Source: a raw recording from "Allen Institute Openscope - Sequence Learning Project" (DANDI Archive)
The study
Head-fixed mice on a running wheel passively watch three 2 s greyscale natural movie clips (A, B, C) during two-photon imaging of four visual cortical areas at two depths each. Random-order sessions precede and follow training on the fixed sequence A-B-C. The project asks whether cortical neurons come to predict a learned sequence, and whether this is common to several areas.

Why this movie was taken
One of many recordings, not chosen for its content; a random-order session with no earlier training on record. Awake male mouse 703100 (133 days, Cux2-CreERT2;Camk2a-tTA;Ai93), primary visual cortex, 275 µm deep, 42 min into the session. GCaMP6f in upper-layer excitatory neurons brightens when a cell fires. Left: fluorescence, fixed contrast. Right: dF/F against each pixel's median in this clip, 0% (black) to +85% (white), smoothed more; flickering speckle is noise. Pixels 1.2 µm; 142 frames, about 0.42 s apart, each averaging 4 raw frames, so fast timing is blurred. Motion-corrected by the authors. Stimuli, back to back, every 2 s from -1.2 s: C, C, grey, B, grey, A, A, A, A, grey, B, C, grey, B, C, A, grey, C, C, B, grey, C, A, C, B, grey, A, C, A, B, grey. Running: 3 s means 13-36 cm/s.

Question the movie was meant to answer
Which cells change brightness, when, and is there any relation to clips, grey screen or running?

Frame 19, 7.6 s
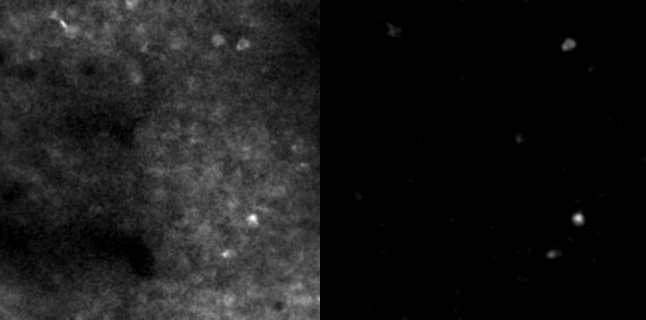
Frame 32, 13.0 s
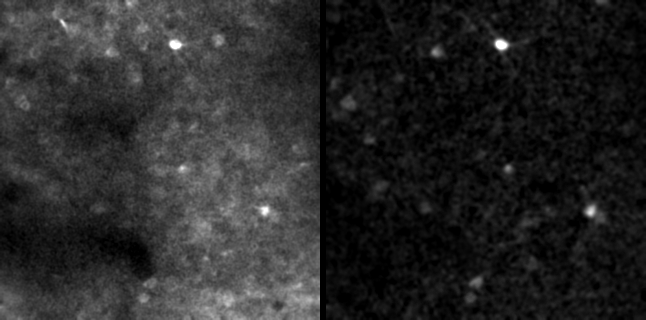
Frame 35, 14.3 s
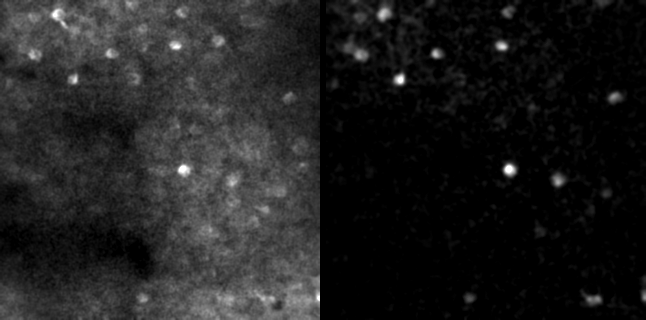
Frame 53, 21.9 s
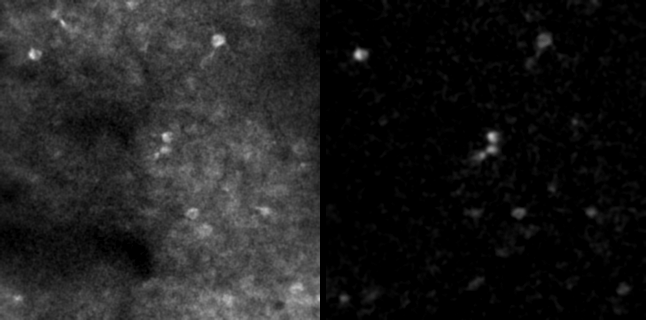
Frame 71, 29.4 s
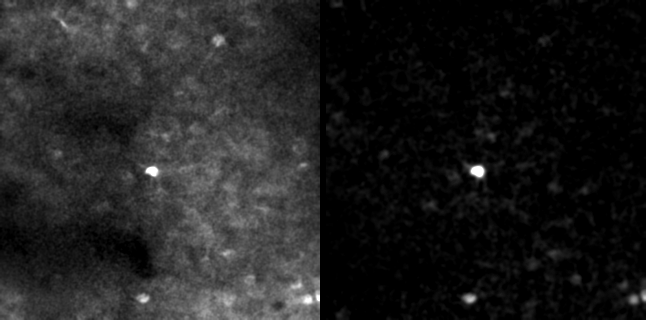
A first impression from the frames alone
Nearly the same four-cell group returns in two grey screens 32 s apart, both after clip B. Seen: at 7.6-8.4 s and at 40.3 s the sparse active set in grey is almost the same. It includes the soma right of centre, two lower-right somata and a bilobed soma near the upper-right corner. Both greys follow B. Greys after A (18.5 s) and C (23.5 s) share one or two of these cells but add others, including another lower-right soma that the post-B greys lack. The third post-B grey (50.4 s) shows only two of the four. Inference: grey activity may be an ensemble shaped by the preceding clip (offset response, trace or reactivation), not a general blank-screen response. The notes follow single grey cells, not this co-membership.

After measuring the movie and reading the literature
Same four cells in two blanks; clip-link unproven
Four visual-cortex cells were active in two blank-screen periods 32 s apart, both after the same film clip, but with only seven blanks to compare the link to that clip cannot be told from cells that are often active anyway plus chance.

The decisive test, comparing greys after the same and different clips over the whole session, cannot be run on one minute with three complete greys after B and two each after A and C. The tests that could be run do not show clip dependence and do not exclude it.

What is seen: when the screen goes grey few V1 cells fire, and four of four named cells rise by 0.23-0.71 dF/F in two greys 32 s apart, both after clip B, against noise of 0.03-0.04 and shifts under 0.3 px. No other grey contains all four, including the third complete post-B grey, which has two. The cells start in turn over 1-2 s rather than together, and a fifth joins only the second time.

What the match means is open. One lower-right cell fires in five of seven greys but three of 22 clips, and is the only one of the four whose preference for grey survives correction, in two of four settings (p 0.012-0.075). The central cell also fires in five of seven, but its preference is only nominal. The other two fire in clips too, often together. So a match could come from cells that are often active plus luck: a trio mixing post-B and post-C greys is as alike as the post-B trio (0.300 against 0.301), the label test gives p 0.105-0.133, and such an overlap somewhere among the greys is expected about half the time or more.

Several results go the other way. All four cells lean to post-B greys. The matched pair is the most alike of 21 and stays so without the central cell, or without it and the lower-right cell. Without the lower-right cell the post-B trio still ranks first of 35. Its overlap, for a pair named in advance, has p 0.01-0.07. Pooling the two V1 movies gives p 0.01-0.09 over five uncorrected windows. None of the cells had an onset in the two cases where B ran into C. Nor is a dedicated grey pool shown: the count of grey-preferring cells is not above chance.

Could processing produce it? The rises are in the raw panel, so dF/F display did not create them. Averaging four frames limits delays to about 0.42 s and can blur clip end into grey onset, but the later rises are outside that. Excerpting matters most: one minute with seven greys can make a chance pair look clip-specific.

Early and late grey cells in untrained V1 are known (PMC10849505). Only dependence on the preceding natural clip would be new, and its cause, whether offset response, trace, eye position or running, is untested.

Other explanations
1) Grey activity is partly shaped by the preceding clip (offset response to its last frames, or a trace): about 30%; a dedicated B ensemble under 5%. For: the 'against' list above. Pooled p for the two V1 movies 0.04 full, 0.09 (0.6-2.1 s), 0.03 early, 0.04 late, 0.0095 unbinned; all five movies 0.07, 0.28, 0.04, 0.12, 0.03; post hoc and uncorrected. In the two cases where B ran into clip C, 0 of 5 cells had a detected onset (largest rise 0.11, BI), so grey as well as B may be needed; n=2. Against: post-C pair r=0.00, post-A pair 0.13; label test not significant; without the four cells the post-B trio ranks 13 of 35 (expected, as they were picked for the match).
2) Residual calcium from clip B: about 5% as the main cause. L1 was already raised late in the second B; BI, L2 and mid rise anew after grey onset.
3) Running or eye movement: about 10%. Speed was 28 cm/s at 6.8 s and 34-36 at 38.8 s, 19 at 48.8 s; but 28 at 30.8 s without the set. Whole-clip correlation with speed: BI 0.31, others 0.11-0.16. Eye position not available.
4) Motion or display artefact: under 2%.

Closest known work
Nearest, PMC10849505 (opened, passages): L2/3 mouse V1, grating sequences with 800 ms grey gaps. Reports grey-responsive cells, a population active about 300 ms after grey onset and another ramping to its end, present before training, and a decoder that could often tell which sequence a grey belonged to (the authors suspected change over the session). Same: cells active early and late in grey in untrained V1. Differs: gratings, fixed sequences, 0.8 s grey; here natural clips in random order and 2 s grey. Left as new: only dependence on the preceding natural clip, which is not established here.
PMC8376248 (opened, passages): recurring ensembles in L2/3 visual cortex and cells tuned to interstimulus periods; one grating stimulus, and the passages read show no test of the preceding stimulus.
PMC4537103 (opened, passages): late, orientation-selective V1 activity 0.4-2 s after a flash; brief gratings, and flash duration was critical.

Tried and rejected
- My first reading, a small pool of grey cells with fixed delays, was tested in a check and narrowed: only L2 survives correction, and mid's delay varies.
- Label permutation on time-binned grey vectors, 5 movies, 5 windows: weak and inconsistent. Positive control: the vectors separate same from different stimulus (r 0.175 vs -0.008 here), but barely in 15500 (0.026 vs 0.005) and weakly in 14738 (0.053 vs -0.002), where a null says little.
- A stricter count gave a C/A pair (2.8 and 30.8 s) 4 shared cells against 3 for the B pair; other thresholds reversed it (3 vs 4 at 0.12), so it is not used.
- Matching to the same mouse's later V1 movie: similar vessel layout, no cell-level match, no grey.
- Could not be run: whole-session traces, eye position, the last frames of each clip.

